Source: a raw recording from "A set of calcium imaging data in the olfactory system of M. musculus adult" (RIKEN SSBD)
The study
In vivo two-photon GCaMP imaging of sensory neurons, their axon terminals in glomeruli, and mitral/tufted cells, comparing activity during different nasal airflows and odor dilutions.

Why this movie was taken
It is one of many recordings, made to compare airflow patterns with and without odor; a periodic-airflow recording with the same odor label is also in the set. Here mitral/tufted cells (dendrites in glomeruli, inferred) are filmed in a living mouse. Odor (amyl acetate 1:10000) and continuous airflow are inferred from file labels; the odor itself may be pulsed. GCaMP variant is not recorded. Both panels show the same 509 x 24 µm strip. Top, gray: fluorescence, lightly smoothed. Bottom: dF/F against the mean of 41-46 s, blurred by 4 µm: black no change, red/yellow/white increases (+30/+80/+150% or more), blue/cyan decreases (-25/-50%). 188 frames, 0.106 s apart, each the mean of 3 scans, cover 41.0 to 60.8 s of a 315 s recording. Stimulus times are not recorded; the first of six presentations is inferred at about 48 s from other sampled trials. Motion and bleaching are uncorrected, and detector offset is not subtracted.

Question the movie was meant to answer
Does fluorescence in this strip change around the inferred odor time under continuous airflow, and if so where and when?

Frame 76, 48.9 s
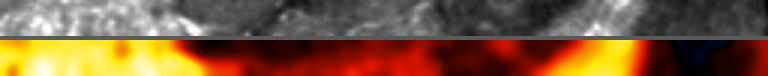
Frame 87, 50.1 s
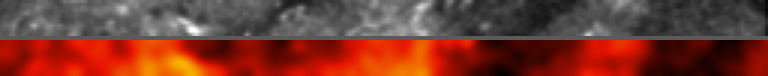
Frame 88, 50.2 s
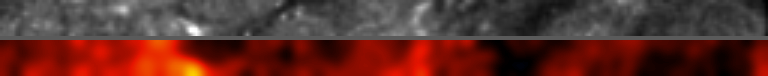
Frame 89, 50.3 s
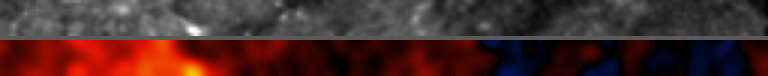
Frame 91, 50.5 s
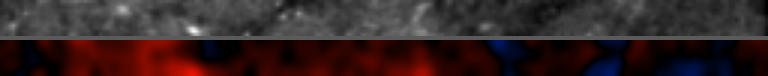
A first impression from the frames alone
Odor response comes in repeated peaks despite continuous airflow and a baseline without a shared beat. Seen: two strong peaks about 0.55-0.6 s apart, a deep trough between them, then weak after-bursts at 51.0 and 51.5 s in the brightest-spot territory. The shared 0.6 s beat was not evident before odor. A third shared peak near 50.2-50.3 s is missing, so this is not a clean oscillator. Inference: possible causes are pulsed odor delivery, breathing that modulates only an already driven network, or an intrinsic excitation-inhibition cycle released by odor.

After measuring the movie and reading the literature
Two odor peaks probably follow two odor pulses
In one odor presentation under steady nasal airflow, mouse olfactory bulb tissue brightened in two bumps about 0.5-0.6 s apart, and because the same tissue gave nearly the same two bumps when artificial sniffs came every 0.6 s, the likeliest but untested cause is that the odor itself came in two pulses.

The cause of these peaks is untested: no odor, valve or breathing trace exists, and no steady-odor control, receptor-axon movie or later presentation could be opened. What follows rests on one presentation in each of two movies.

Seen: in 3 of 3 responding territories odor evokes two peaks, 0.535, 0.61 and 0.58 s apart, with troughs at roughly half the peak height and many baseline deviations deep. Both panels show this. Before odor there is no shared beat; the test would have found an in-phase beat of 4% at every phase tried and does find a 0.595 s beat in the periodic-airflow movie.

The bursts at 51.0 and 51.5 s are no more prominent than spontaneous bursts. Yet the 51.0 s event is higher than the pre-odor maximum in the left and central traces, so a weak after-response remains possible.

Could processing have made the peaks? Averaging three scans per frame blurs timing to 0.106 s but cannot choose responding territories. Two weakly responding patches stay near baseline motion. A third appears to jump 9-10 µm in the brightest frames; since its neighbours do not, I take this as a registration error. Motion values in a check were understated threefold and are replaced. The excerpt holds only the first of six presentations, so reproducibility is unknown.

The main evidence on cause is the periodic-airflow movie of the same strip. It also shows two peaks in 3 of 3 territories. The raw traces correlate at 0.976-0.989 after a shift of 0.23-0.33 s, but one smooth bump already explains r=0.93-0.97. With that bump removed, the double-peak residuals still agree at 0.92-0.95, at lags close to the onset difference. The simplest inference is that odor arrived in matching pulses within steady air, as the record allows.

Several measurements do not fit perfectly. Intervals differ between territories, left and right troughs are shallower than under periodic airflow, the central lag differs between movies, and decay rates did not distinguish silence from inhibition. Smearing of odor in steady flow could explain the troughs; this was not tested. Breathing that acts only during odor, or an intrinsic cycle, therefore remain possible at about 10% and 8%.

Among papers opened, the nearest shows mouse mitral and tufted cells following 2 Hz odor pulses. Another states that slow patterning was not seen under continuous odor. The likely source, Iwata et al. 2017, was not read; a later paper says it examined odor phase without mechanical stimulation, which would need a cyclic odor. Pulsed delivery is about 80% likely, and the finding is ordinary.

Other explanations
1. Breathing or nasal pressure modulating an already driven network (about 10%). For: odor raised the share of rat M/T cells with respiration-linked membrane oscillation from 33 to 67% (PMC3432043). Against: no shared 0.6 s beat before or after odor, with 4% sensitivity before; no 1.7 Hz motion peak in the baseline here. A beat expressed only during odor is not excluded.
2. Intrinsic excitation-inhibition cycle released by steady odor (about 8%). For: shallower troughs; unequal intervals; a possible weak event at 51.0 s. Against: spontaneous bursts are slower (about 1 Hz) and uncorrelated between territories; the double-peak residual matches the periodic movie; literature on continuous odor.
3. Single odor step with adaptation and rebound (about 1%). Against: the two-peak residual matches the periodic movie.
4. Motion, scan, averaging or display artefact (about 1%). Against: two stable patches, lagged regional peaks, both panels agree. Averaging three scans per 0.106 s blurs and could alias fast signals, but aliasing would not select the responding territories during odor only.

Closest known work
Nearest opened: PMC9145232 (Dasgupta et al.). Same: mouse M/T cells follow odor pulses near this rate (2 Hz: 29/70 cell-odor pairs; amyl acetate among odors used for units). Differs: electrophysiology, anaesthetised mice with stimuli linked to breathing, known odor timing. If the odor was pulsed here, nothing of principle is left as new.
- PMC3432043 (opened): no slow patterning under continuous odor or without air stimulation (citing earlier work); rat, intracellular.
- PMC3027679 (opened): continuous clean airflow induced no slow LFP rhythm; rat; agrees with the beat-free baseline.
- PMC8127944 (opened): M/T glomerular calcium follows odor plumes; mouse, natural plumes.
- PMC13330860 (opened): sniff-aligned theta in human bulb; the nearest internal-rhythm idea, but sniff-triggered.
- PMC7378796 (opened): sniff-locking seen with GCaMP6f; normal respiration.
- PMC12506969 (opened): summarises Iwata et al.
- PMC6597857 (opened): artificial inhalation at 0.25 Hz with M/T imaging.
- Iwata et al. 2017: not opened.

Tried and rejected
- Motion in a check was divided by three in error (a displayed pixel is 0.66 µm) and so understated; replaced by a check. A check failed partway on a library argument, after printing the frame-repeat check.
- Raw r of 0.98 between movies as proof of a two-pulse template: rejected as weakly specific, since one bump gives 0.93-0.97; replaced by residual correlation.
- Decay rates as a test of active inhibition: not decisive.
- Spectral analysis of the response: two cycles are too few.
- After-bursts as continuation of the rhythm: prominence within spontaneous range, though the 51.0 s event is high in level and also present centrally, so left open.
- Different central lag between movies: seen, not pursued; one presentation each, about one or two frames, with the periodic central colour signal saturated.
- Source paper searches failed.

